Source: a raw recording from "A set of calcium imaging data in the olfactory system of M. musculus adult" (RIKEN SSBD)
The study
In vivo two-photon GCaMP imaging of the adult mouse olfactory system, from sensory neurons to mitral/tufted cells, comparing activity during nasal airflow (natural breathing, artificial sniffing or continuous flow) and during odors at several dilutions. Narrow strips were scanned at about 28 Hz to follow single sniff cycles.

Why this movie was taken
It is one trial of a series that also includes odor trials such as benzaldehyde 1:2000. Here the stimulus is an increase in nasal airflow (rates unknown) during artificial sniffing, one cycle per 0.6 s (inferred). The region is olfactory bulb glomeruli; that the signal is in mitral/tufted cell dendrites is inferred. The GCaMP variant is not recorded. Both panels show the same 497 x 24 µm strip. Top: gray fluorescence. Bottom: dF/F against the mean of 36-41 s; black no change, red +30%, yellow +80%, white +150% or more, blue -25%, cyan -50%. The 265 frames, 0.106 s apart (each the mean of 3 scans), cover 36.0-63.9 s of a 70 s recording. Stimulus times are not recorded; onset near 43 s is inferred and the end is unknown. There is no motion or bleaching correction, so drift can mimic change. The trial may be uneventful.

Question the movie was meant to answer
Does calcium signal in this strip change when nasal airflow is increased, and if so where, when and in what direction?

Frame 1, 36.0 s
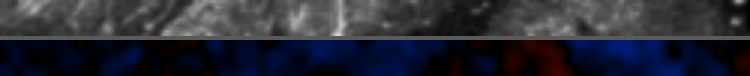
The strip crosses the input layer of the olfactory bulb, where each glomerulus gathers axons from sensory neurons expressing one odorant receptor. There they release glutamate onto the apical tufts of mitral and tufted cells, while periglomerular and short-axon cells curb release and inhibit the tufts. GCaMP brightens when calcium enters active processes; here it probably reports mitral/tufted dendrites. In other work, many mouse sensory neurons also respond to air pressure, through the same cAMP cascade that odorants use, so airflow alone can drive glomeruli in time with sniffing. This trial asks whether stronger flow raises calcium, or lowers it where inhibition wins.

At present the network is in its resting state under artificial sniffing. Resting GCaMP outlines oblique and upright fibres, probably dendrites, within finely textured neuropil; a dim gap, perhaps a vessel or a border between glomeruli, separates this from a second neuropil territory. Calcium sits slightly below the baseline mean across much of the strip, with one weak rise in the second territory beside tissue that is slightly low. Such small, opposite departures could be a phase of the sniff cycle, spontaneous activity, or slight tissue movement. This frame falls inside the baseline window, so it shows no flow response.

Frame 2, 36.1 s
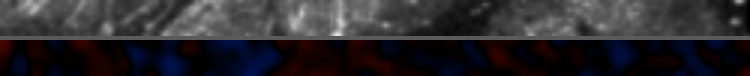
The glomerular network is still at rest, and nothing here counts as a response to airflow. Across one tenth of a second, about a sixth of a sniff cycle, the broad shallow deficit lifts: neuropil around the bright upright fibre goes from slightly below to slightly above its mean, and most of the second territory returns close to baseline. A sniff-locked pulse of sensory input could lift both territories together, but one step cannot show a rhythm.

The weak rise noted earlier in the second territory has mostly faded. GCaMP usually takes a few hundred milliseconds or more to dim after calcium falls, so that patch was more likely noise than a dendritic transient. Among the oblique fibres, weak gains and losses now alternate in slanted bands. The fibres themselves hold position to well under 0.1 µm, too little to brighten and dim their edges this much, so the bands are probably noise as well. Changes this small set the flicker that any flow response must exceed.

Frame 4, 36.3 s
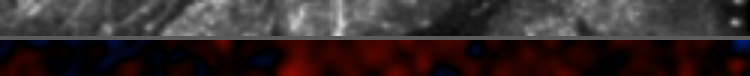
Calcium rises together in two stretches of glomerular neuropil, probably as one artificial sniff delivers a pulse of sensory input. The neuropil around the upright fibre steps up within about 0.1 s, joined more weakly by the second territory, and both stay raised at 36.3 s, averaging about 7% and 3-4% above their means. The granular neuropil beyond the thin dim seam, and the oblique fibres past it, stay at baseline.

The rise stops sharply at that seam, so the granular neuropil and the upright-fibre neuropil, which I had grouped together, may belong to different glomeruli. Glomeruli receive different receptor types, and in other work these differ in airflow sensitivity, so unequal sniff drive is plausible. A slight change in focal depth could also brighten tissue broadly, and weak gains now reach parts of the dim gap too. A repeat every 0.6 s would favour sniff-locked input, though respiration-linked movement could share that rhythm. This is still baseline activity, before the flow increase.

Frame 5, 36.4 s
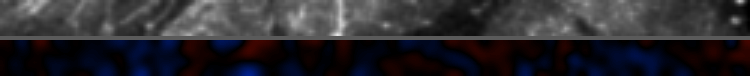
The glomeruli fall back to their resting level, as expected if one sniff's input has paused. Within about 0.1 s the neuropil around the upright fibre drops from about 7% above its mean to its mean, and much of the second territory slips slightly below. Calcium must be pumped out and then unbind from GCaMP before the dye dims, so a full return this fast would be surprising after a large transient. The rise was small, however, and a fast variant could follow it; the variant here is unknown.

Tissue movement from breathing or blood-vessel pulsation could also brighten and dim the strip. Sideways movement fits poorly, because fibres hold position to well under 0.1 µm and the small bright processes left of the upright fibre keep their texture; a slight focal shift is harder to exclude. The granular neuropil across the seam stayed flat through both the rise and the fall, which fits a separate glomerulus with weaker sniff drive better than a focal shift shared by the whole strip.

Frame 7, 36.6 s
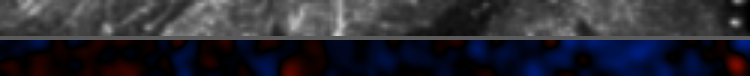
The glomeruli on both sides of the dim gap dip together, most clearly in the second territory's core, which averages about 5-6% below its mean, 10% at its lowest spots, and stays there at 36.6 s. Around the upright fibre the dip, about 4%, partly recovers within 0.1 s, while the oblique-fibre region stays at baseline.

The strip was also broadly low at 36.0 s, so low, high and low again spans about one 0.6 s sniff. Receptor input that waxes and wanes with each sniff would swing calcium around its mean this way, though one cycle is not a rhythm. Movement remains a weaker rival: the small bright puncta at the far edge pair a gain with a loss, hinting at a tiny shift there, but the fibres stay in place. A focal shift could still contribute. Inhibition from periglomerular cells could deepen a trough, but nothing here isolates it. This is still baseline.

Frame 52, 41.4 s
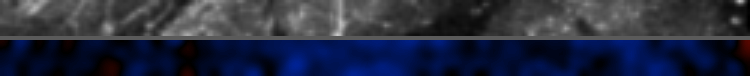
The glomeruli are still in their pre-stimulus state, and their small rises and falls now look like a rhythm. The neuropil around the upright fibre and the second territory is low at 40.8 s, slightly above its mean at 41.0-41.1 s, and low again by 41.3-41.4 s. That matches the earlier low-high-low sequence eight 0.6 s cycles before, at the same phase, so sniff-locked receptor input becomes more plausible. In other mice, receptor input imaged with calcium dyes also locks to the sniff (PMC7378796).

The drive is unequal. Resting calcium swings by about 12% around the upright fibre and 10% in the second territory's core, but only 3-4% in the granular patch across the seam and among the oblique fibres. The step at the seam fits a border between glomeruli whose inputs differ in airflow sensitivity. Sideways movement is too small to make this rhythm; a focal shift remains possible, but would have to spare the granular patch and the far-edge puncta.

The trough around the upright fibre is now about 9% below the mean, somewhat deeper than at 40.8 s but similar in kind. This is not evidence of added inhibition or of a flow response.

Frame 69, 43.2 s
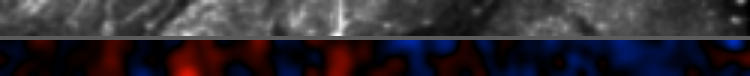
Calcium may be starting to rise in the granular neuropil between the oblique fibres and the dim seam, but one frame cannot establish a response. Near the inferred flow onset, this patch climbs within about 0.1 s to roughly 30% above its mean at its brightest edge, beyond the earlier 10-15% swings. The upright fibre gains more weakly, while the second territory stays slightly low.

The timing is unusual. The familiar low-high-low cycle runs from 42.6 to 43.1 s, but 43.2 s, three sniffs after the 41.4 s trough, should again be low. Stronger flow could recruit pressure-sensitive receptor axons and depolarise mitral/tufted dendrites sooner or harder, in some glomeruli only. Movement remains a rival: puncta at the far edge pair gains with losses at 43.0-43.1 s, and a thin process among the oblique fibres stays raised through the troughs, as slow drift would allow. A rise that persists or repeats across whole neuropil would favour calcium.

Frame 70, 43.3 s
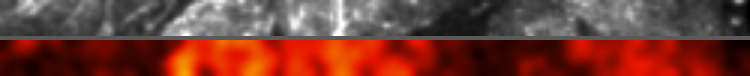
The glomeruli are now probably responding to the stronger airflow: calcium jumps across whole stretches of neuropil within about 0.1 s. The granular neuropil beside the oblique fibres and the neuropil around the upright fibre rise together, averaging about 38% and 34% above their means and reaching 45-55% in their brightest parts. The second territory's core goes from slightly low to about 23%, while its flank beside the dim gap has only reached about 10%. These gains far exceed the baseline swings, and fibres stay in place while the dim gap and oblique fibres gain little, so movement alone is a poor explanation, though a small focal shift may add to it.

Pressure-sensitive receptor axons firing together would release enough glutamate to depolarise the tufts and admit calcium through NMDA receptors and voltage-gated channels. Trace odor carried by the stronger flow could act the same way. The unequal sizes fit glomeruli with different airflow sensitivity. The rise crosses the dim seam, so tissue on both sides is driven by flow, but the resting sniff swing stopped at that seam, which therefore still looks like a glomerular border. The response weakens sharply at the oblique fibres. Any inhibition is outweighed for now.

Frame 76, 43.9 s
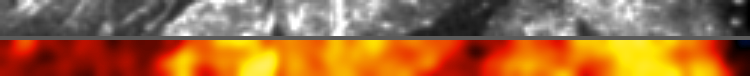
The stronger airflow now drives the glomeruli in repeated pulses on a raised calcium level. The neuropil around the upright fibre peaks near 70-80% at 43.4-43.5 s, sags to about 45% by 43.8 s, then rebounds at 43.9 s, one 0.6 s sniff after the first steep rise. This rhythm, with fibres holding their outlines, strongly favours sniff-locked receptor input. Calcium never returns to baseline between pulses, probably because clearance and GCaMP unbinding outlast the sniff; feedback inhibition of receptor terminals could help the sag, but is not isolated here.

The second territory's core lags slightly, peaking around 43.5-43.6 s. Its flank beside the dim gap climbs more slowly, to about 65% by 43.7 s, and barely dips. I treated this territory as one unit, but the flank may be a separate glomerulus with later input. Oblique fibres reach only 20-30%, and the dim gap's smaller gain is probably out-of-focus light.

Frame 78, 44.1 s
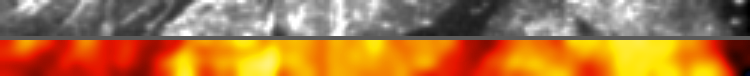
The second pulse of airflow input now reaches the oblique-fibre region, about 0.1 s after the strongly driven glomerular neuropil crests. Calcium among the oblique fibres climbs from about 19% above the mean at 43.9 s to 30% at 44.1 s, with spots near 50%. Their first crest, about 26%, also came about 0.1 s late, so this is a repeated lag and not new recruitment. The granular patch beside the seam crests at 44.0-44.1 s, averaging about 85% with spots near 100%; the second territory's core holds near 80%, and its flank gains a little.

Glow from the neighbouring neuropil explains the last step poorly, because that neuropil barely changes and the border strip beside it gains least. Fibres hold position and gains are not paired with losses, so calcium entry is more likely than sideways movement. These processes may belong to a glomerulus with weaker or later receptor input, or receive excitation through local circuits; out-of-focus activity above or below remains possible.

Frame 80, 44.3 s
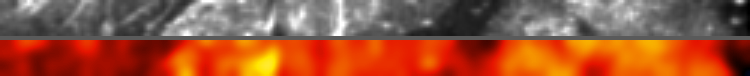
The glomeruli are now in the trough of the second sniff, as receptor input presumably pauses and calcium is cleared. The neuropil around the upright fibre falls fastest, from about 65% above its mean to 38% within 0.2 s, and the oblique fibres drop from about 30% to 21%. The first sag was under way at the same point one 0.6 s cycle earlier, which supports pacing by airflow.

The second territory's core falls almost as steeply, from about 78% to 50%, and the granular patch beside the seam from about 86% to 64%, although it still holds the most calcium. Only the flank barely dips, from about 59% to 51%, as in the first cycle, so input there may last longer or calcium may leave more slowly.

The oblique fibres rose late but fall with their neighbours, so they too probably follow the sniff, though shared out-of-focus light or a focal shift could contribute. Feedback inhibition may speed the decline, but passive clearance could also produce it.

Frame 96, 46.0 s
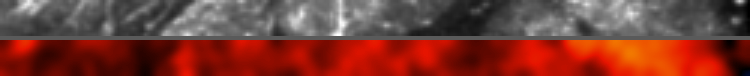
The airflow response is weakening throughout the glomerular neuropil while still pulsing with each sniff. Around the upright fibre, crests that averaged about 65% now stop near 35%, with a trough near 22% at 45.6 s. The granular patch between the oblique fibres and the seam has halved, from about 66% to crests near 32%, and the oblique fibres from about 30% to 15%. The second territory's core keeps the largest pulse, climbing from about 22% to nearly 50% within 0.2-0.3 s before easing to 40% at 46.0 s.

Crests have fallen to roughly half everywhere, slightly less in the core, which suggests a largely shared cause. Receptor axons may be adapting through calcium feedback on their cAMP-gated channels, or periglomerular inhibition may be reducing glutamate release; weaker flow would also reduce all territories together.

The flank no longer holds its calcium: it has fallen from near 60% to about 25% and pulses by only about 4%, cresting with the core at 45.9 s. Its small pulses, more than any delay, now set it apart and keep a separate glomerulus plausible.

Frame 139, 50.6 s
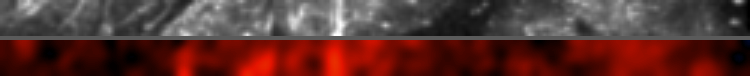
The airflow response has shrunk but persists, and the glomeruli still follow each sniff. The second territory's core has lost its lead: near 50% above its mean at the 45.9 s crest, it now reaches only about 20-24% and falls to about 5% by 50.4 s. The neuropil around the upright fibre crests near 22%, and the fibre itself near 30%; it drops almost to its mean at 50.4 s, then rises again. The oblique fibres stay within a few percent of baseline.

The troughs now come close to the baseline mean in most neuropil, but resting troughs lay 5-10% below it, and the 20% swing around the upright fibre exceeds the resting 12%. Airflow therefore probably still drives the tufts more strongly than at rest, while receptor adaptation or presynaptic inhibition limits each pulse; a partly reduced flow could look the same. The granular patch keeps about 10% through the trough, perhaps reflecting slow local calcium clearance. Narrow gains at its edge and beside the seam may owe something to tissue drift. No broad, lasting drop below baseline indicates net suppression.

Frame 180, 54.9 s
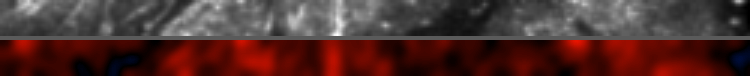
The glomeruli still respond to the airflow, though weakly. At 54.6 s calcium around the upright fibre, in the second territory's core and in the granular patch returns to the baseline mean, then rebounds by 54.8-54.9 s to about 13-16%. The resting cycle ran from about 5-10% below the mean to about 5% above, so the swing is close to resting size but rides on a level still raised by several percent. The granular patch shows this best: it scarcely pulsed at rest, yet crests near 16%.

The trough keeps the 0.6 s timing seen before and during the response, so airflow mainly changed the size and level of the sniff-locked signal, not its rhythm. The momentary dip therefore does not show net inhibition.

The second territory's flank, once slow to clear, now swings from slightly below its mean to about 7% above, so its retained calcium has gone. Strong but incomplete adaptation to continuing flow, or weaker flow, would both fit; a complete return to resting input fits the granular pulse poorly.

The narrow gain at the upright fibre lies toward one edge, which favours slight tissue drift over locally retained calcium.

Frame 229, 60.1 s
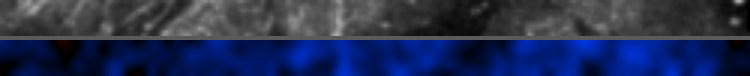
The glomeruli have moved below their resting level: through a whole sniff cycle, the neuropil around the upright fibre and the second territory's core stay roughly 8-18% below their means, with no crest above baseline. The oblique fibres are about 5% low and the granular patch 4-9% low.

The stronger flow has probably ended, leaving adapted receptor axons that respond weakly to ordinary sniffs, so the tufts lose calcium their baseline sniff input normally maintained. The pattern fits this: the deficit is deepest where resting sniff swings were largest, whereas the granular patch, among the strongest responders to flow but barely sniff-driven at rest, falls little. The swing itself is also smaller, about 9% around the upright fibre against 12% at rest, and only a few percent in the core. Lingering periglomerular inhibition or membrane hyperpolarisation after strong firing could add to this.

The far-edge puncta keep their brightness and fibres hold position, so uniform bleaching or sideways drift fits poorly. Local bleaching or a slow focal shift could still contribute, most of all in the core, which was already declining slowly before the flow response; recovery would favour physiology.

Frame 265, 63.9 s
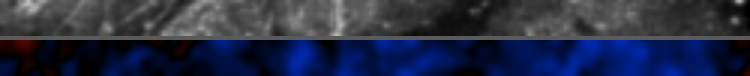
The glomeruli end the movie still below their resting level, yet each sniff continues to modulate them. The neuropil around the upright fibre and the second territory's core sink to roughly 15-18% below their means at 63.5-63.6 s, then recover within about 0.2 s to about 7% and 11% below, without an above-baseline crest. The trough keeps its original 0.6 s phase.

The last swing around the upright fibre, about 11%, is near resting size, but the core's, about 4%, is less than half its resting 10%. A uniform fall in tonic calcium would not explain that difference, so weaker sniff drive to the core, from adapted receptor axons or lingering inhibition, probably adds to a lower tonic level. Respiratory movement is too small to account for the swing sideways, though a focal component cannot be excluded.

Recovery is at most slight. Small gains among the oblique fibres at the near edge, and a gain-loss pair across the upright fibre, suggest tissue drift; local bleaching or focal change also remains possible. Overall, stronger flow probably produced an early, uneven, sniff-locked calcium rise that decayed, with the late deficit less certain.

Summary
Olfactory glomeruli appear to turn each pulse of nasal air into calcium entry, probably as pressure-sensitive receptor axons release glutamate onto mitral/tufted dendrites. From 36 to 43 s calcium swung with the 0.6 s sniff, by about 12% around the upright fibre and 10% in the second territory's core, but only 3-4% in the granular patch and oblique fibres. The sharp step at the dim seam, repeated in a benzaldehyde trial of the same field, suggests a glomerular border. Calcium jumped at 43.2-43.5 s, then pulsed on a raised level, averaging about 65% around the upright fibre and in the granular patch and 80% in the core by 44 s, with spots near 100%. Oblique fibres gained least, about 30%.

The response then halved in every territory by 46 s and persisted as weaker pulses. The last full crest came at 54.8-54.9 s, when the granular patch still reached 16%, and calcium fell below its mean by 55.8 s. The odor response also collapses from about 55 s, so the stimulus probably lasted about 12 s. Calcium then stayed low to 63.9 s, with the sniff swing reduced by a third around the upright fibre and by half in the core.

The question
Yes: calcium rises, clearly in timing and direction but only partly in cause. Frames at 43.2-43.3 s show the onset, 43.9-44.1 s the strongest pulses, 46.0 s the shared decline and 54.9 s the last pulse. The rise is largest in the core, granular patch and upright-fibre neuropil. Fibres hold position to a small fraction of a micrometre and the gains far exceed baseline swings, so sideways movement cannot explain it, although focal shifts may alter its size. The map resembles the benzaldehyde response, so trace odor carried by stronger flow, or generally responsive glomeruli, cannot be excluded. The later decrease (60.1 and 63.9 s) is less secure without bleaching or focus correction. One trial with unrecorded stimulus times cannot prove that flow caused either change, and mitral/tufted origin is inferred.

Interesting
1. The response falls quickly within about 3 s, then persists as weaker pulses. The similar fractional loss everywhere suggests a shared cause. In other work, habituation after long odor exposure arose in receptor neurons (PMC4585128), yet repeated odor reduced bulb output while input stayed steady (PMC8474650). The time course is fairly certain, the mechanism is not. Imaging receptor terminals and dendrites together, with and without GABA-B block, would help separate them.

2. Calcium falls below baseline soon after the pulses stop, and the deficit follows resting sniff drive better than the size of the flow response: the granular patch responded strongly but fell only about 6%. Lost tonic sniff drive could cause this; lingering inhibition or local bleaching could contribute. Confidence is low to moderate. The core also fell below baseline after the odor. Longer recordings should show recovery; a calcium-insensitive reference dye would control for focus, and no-flow trials for bleaching.

3. The second territory's flank lags its core by about 0.1-0.2 s in the first two pulses, then crests with it but pulses far less, suggesting separate glomeruli or unequal input. Confidence is moderate for the early lag and low for a border there; the seam is the better-supported border. Mapping receptor identity, anatomy and odor tuning, with repeated flow steps, would test both.

